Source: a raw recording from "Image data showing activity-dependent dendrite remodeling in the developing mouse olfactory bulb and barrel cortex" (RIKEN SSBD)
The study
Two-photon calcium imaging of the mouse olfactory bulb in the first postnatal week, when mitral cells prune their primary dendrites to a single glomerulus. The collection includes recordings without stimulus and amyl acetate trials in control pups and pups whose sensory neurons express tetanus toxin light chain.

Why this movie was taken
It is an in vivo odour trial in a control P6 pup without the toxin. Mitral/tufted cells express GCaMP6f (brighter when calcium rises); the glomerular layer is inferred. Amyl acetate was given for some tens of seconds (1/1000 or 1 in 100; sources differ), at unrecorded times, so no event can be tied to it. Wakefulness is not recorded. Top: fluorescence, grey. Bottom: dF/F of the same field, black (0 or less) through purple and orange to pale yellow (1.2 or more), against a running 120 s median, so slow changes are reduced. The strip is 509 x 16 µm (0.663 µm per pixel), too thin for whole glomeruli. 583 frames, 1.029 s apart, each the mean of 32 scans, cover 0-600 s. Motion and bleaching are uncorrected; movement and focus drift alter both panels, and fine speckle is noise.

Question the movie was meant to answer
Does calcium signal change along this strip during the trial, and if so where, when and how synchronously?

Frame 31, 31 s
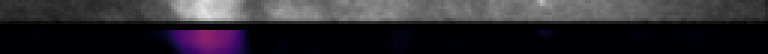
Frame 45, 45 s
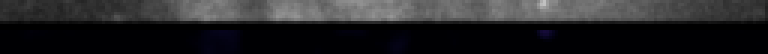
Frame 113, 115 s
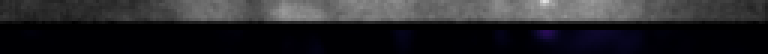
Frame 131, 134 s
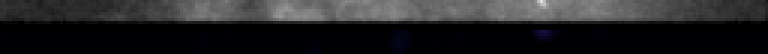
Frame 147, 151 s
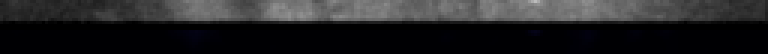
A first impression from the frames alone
Satellite signals during large bursts look like oblique processes and differ from the mid-strip tuft. Seen: near the burst peaks (34, 154, 274, 394, 513 s) weak rises recur at similar tissue sites. At 154 and 394 s they are slanted, elongated bands matching bright strands in raw fluorescence. The farther one is usually strongest toward the strip edge opposite the one where the mid-strip tuft's own bursts (51, 120, 567 s) are strongest, so it is probably a different element. Scattered light would be expected to fall off smoothly rather than pick out strands. Inference: these may be dendrites of cells that also have a tuft in the bursting glomerulus, possibly mitral cells not yet pruned to one glomerulus, or passing lateral dendrites. The signals are weak and displacement can mimic slanted edges.

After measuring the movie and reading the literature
Slanted strands light up with a neighbouring glomerulus
In one movie of a six-day-old mouse's olfactory bulb, a patch flashed five times, 120 seconds apart, and two small, slanted spots up to about 0.1 mm away brightened each time, but the movie cannot show whether they belong to the same cells.

First, what could not be tested: no stimulus record, z-stack or labelled single cells exist, and no burst of the large patch outside the 120 s clock was found. Whether the strands and the flashing patch are the same cells is therefore open.

The strip contains one patch, presumably a glomerulus, that flashes five times. The satellites beside it are real in five of five bursts. Compared with quiet frames at the same tissue position they rise by 20-32 (site 1) and 17-42 raw units (site 2), while the far strip and the tissue between the sites hardly change. With the neighbouring tuft's own events kept in the control, every burst still exceeds the largest quiet block, though at site 2 narrowly in two bursts. In-plane scatter should fade steadily with distance; here two peaks stand either side of a near-zero valley. In the one burst when the tissue had moved, by about 8 um across and 10-12 um along, the pattern moved with it: r 0.93 at the shift, 0.11 without.

Their shape suggests processes. The nearer is a slanted band that reaches the edge of the flashing patch clearly in burst 4 and partly in burst 2; those rows are out of view in the other three. The farther is a short oblique patch with no visible link. The mid-strip tuft is a different element: its map does not correlate positively with the bursts beyond 0.09 in any of five, though its edge overlaps the farther site.

The reader's further step, cells sharing a tuft in the flashing glomerulus, is plausible but untested. Onsets are 119.8-120.15 s apart, and Image0006 has a local rise at the same phase. Image0008 and 0009 are unclear: movement is high there and another phase is stronger. The clock is probably the odour, and a shared odour makes unrelated cells fire together. Timing does not help: the sites lag the unclipped edge by 0.07 +/- 0.09 and 0.09 +/- 0.12 s. One measurement speaks against simple coupling: the farther site falls from 41.5 to 17.1 over trials while the patch's edge does not fall.

Anatomy allows either reading. About 81% of mitral cells have one glomerulus at P6 (PMC10644373), so some remain unpruned; dendrites running away from a glomerulus are also normal (PMC3578271). I put same-cell processes at about 50%, an unpruned second dendrite being 8% of the total, and separately driven cells at about 38%. The likely source paper could not be read; passages of the group's review mention no such strands. What is left is one pup's example of a known kind of event.

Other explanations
1. Separate odour-responsive cells or small tufts of other glomeruli, sharing only the stimulus (about 38%). For: 120 s clock; site 2 declines independently (41.5 to 17.1). Against: site 1's band reaches the large territory (1 clear and 1 partial of 2 bursts that show those rows); no independent activity at site 1. Untested: no burst without the clock.
2. Out-of-focus light from a bright structure above or below (about 8%). For: saturated territory, long left halo, equal timing. Against: two narrow peaks with a near-zero valley; the site 2 to edge ratio changes. No z-stack to test it. In-plane scatter does not fit.
3. Movement or focus change (about 2%). For: tissue shifts throughout. Against: matched-position controls in 5 of 5 bursts, flat far right, burst 4 moved with the tissue.
4. Edge of the mid-strip tuft (about 1% for both sites; more for site 2, where two bursts exceed the tuft-inclusive control only narrowly). Against: silent between-site region.
5. Detector ringing or scan ghost (under 1%): the bands are slanted and moved with tissue in burst 4.

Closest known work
Nearest opened: PMC3578271 (passages): odour-responsive juxtaglomerular cells cluster within 20 um of the parent glomerulus, and basal dendrites of at least 30% of external tufted cells run several hundred um. Same: odour-driven activity around a glomerulus in vivo. Different: juxtaglomerular neurons, not identified oblique strands in a P6 pup. Left as new: only a single-pup example of strands about 65 and 120 um from a flashing patch brightening with it.
PMC11873734 (passages): review of the source group's work; in vivo GCaMP6f imaging of neonates, glomerulus-specific activity from P3; no co-active strands in the passages read.
PMC10644373 (passages): at P6 81.3% of control mitral cells contact a single glomerulus; anatomy only.
PMC7756102 (passages): multi-branch immature type gone by P5, about 90% mature at P7, two-glomerulus 'separated' type persists; anatomy only.
PMC10448113 (passages): Xenopus multi-glomerular cells with odour tuning of their glomeruli; other animal, single cells labelled.
PMC5943276 (passages found not relevant). PMC6325062, PMC8007213, PMC4219419 not opened.

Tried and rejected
Movement: matched-position subtraction, registration, 95 quiet blocks, then displacement-specific controls with tuft events kept. Smooth halo: profile against distance. Same element as the tuft: map correlation and row profiles. Delay behind the large burst: an apparent 1 s lead of the core is a clipping effect; no lag against the unclipped edge. Independent satellite activity: none outside tuft events, while the same trace detects bursts and tuft spill. The earlier claim that all 3 other movies follow the clock was narrowed to 1 of 3.

PROCESSING. The view is averaged (32 scans a frame), smoothed, clipped and gamma-coded, and the dF/F panel is blurred by 4 um. The measurements used the grey panel; averaging cannot create two separated, tissue-following peaks, but it hides delays below a second, and clipping hides the main amplitude. The dF/F panel exaggerates slanted edges during shifts. No exact frame repeats were found; the '292 distinct' note stays unexplained and may halve the effective sample. Registration is whole-pixel in a 7-row strip; only three rows are shared between bursts 1 and 4.

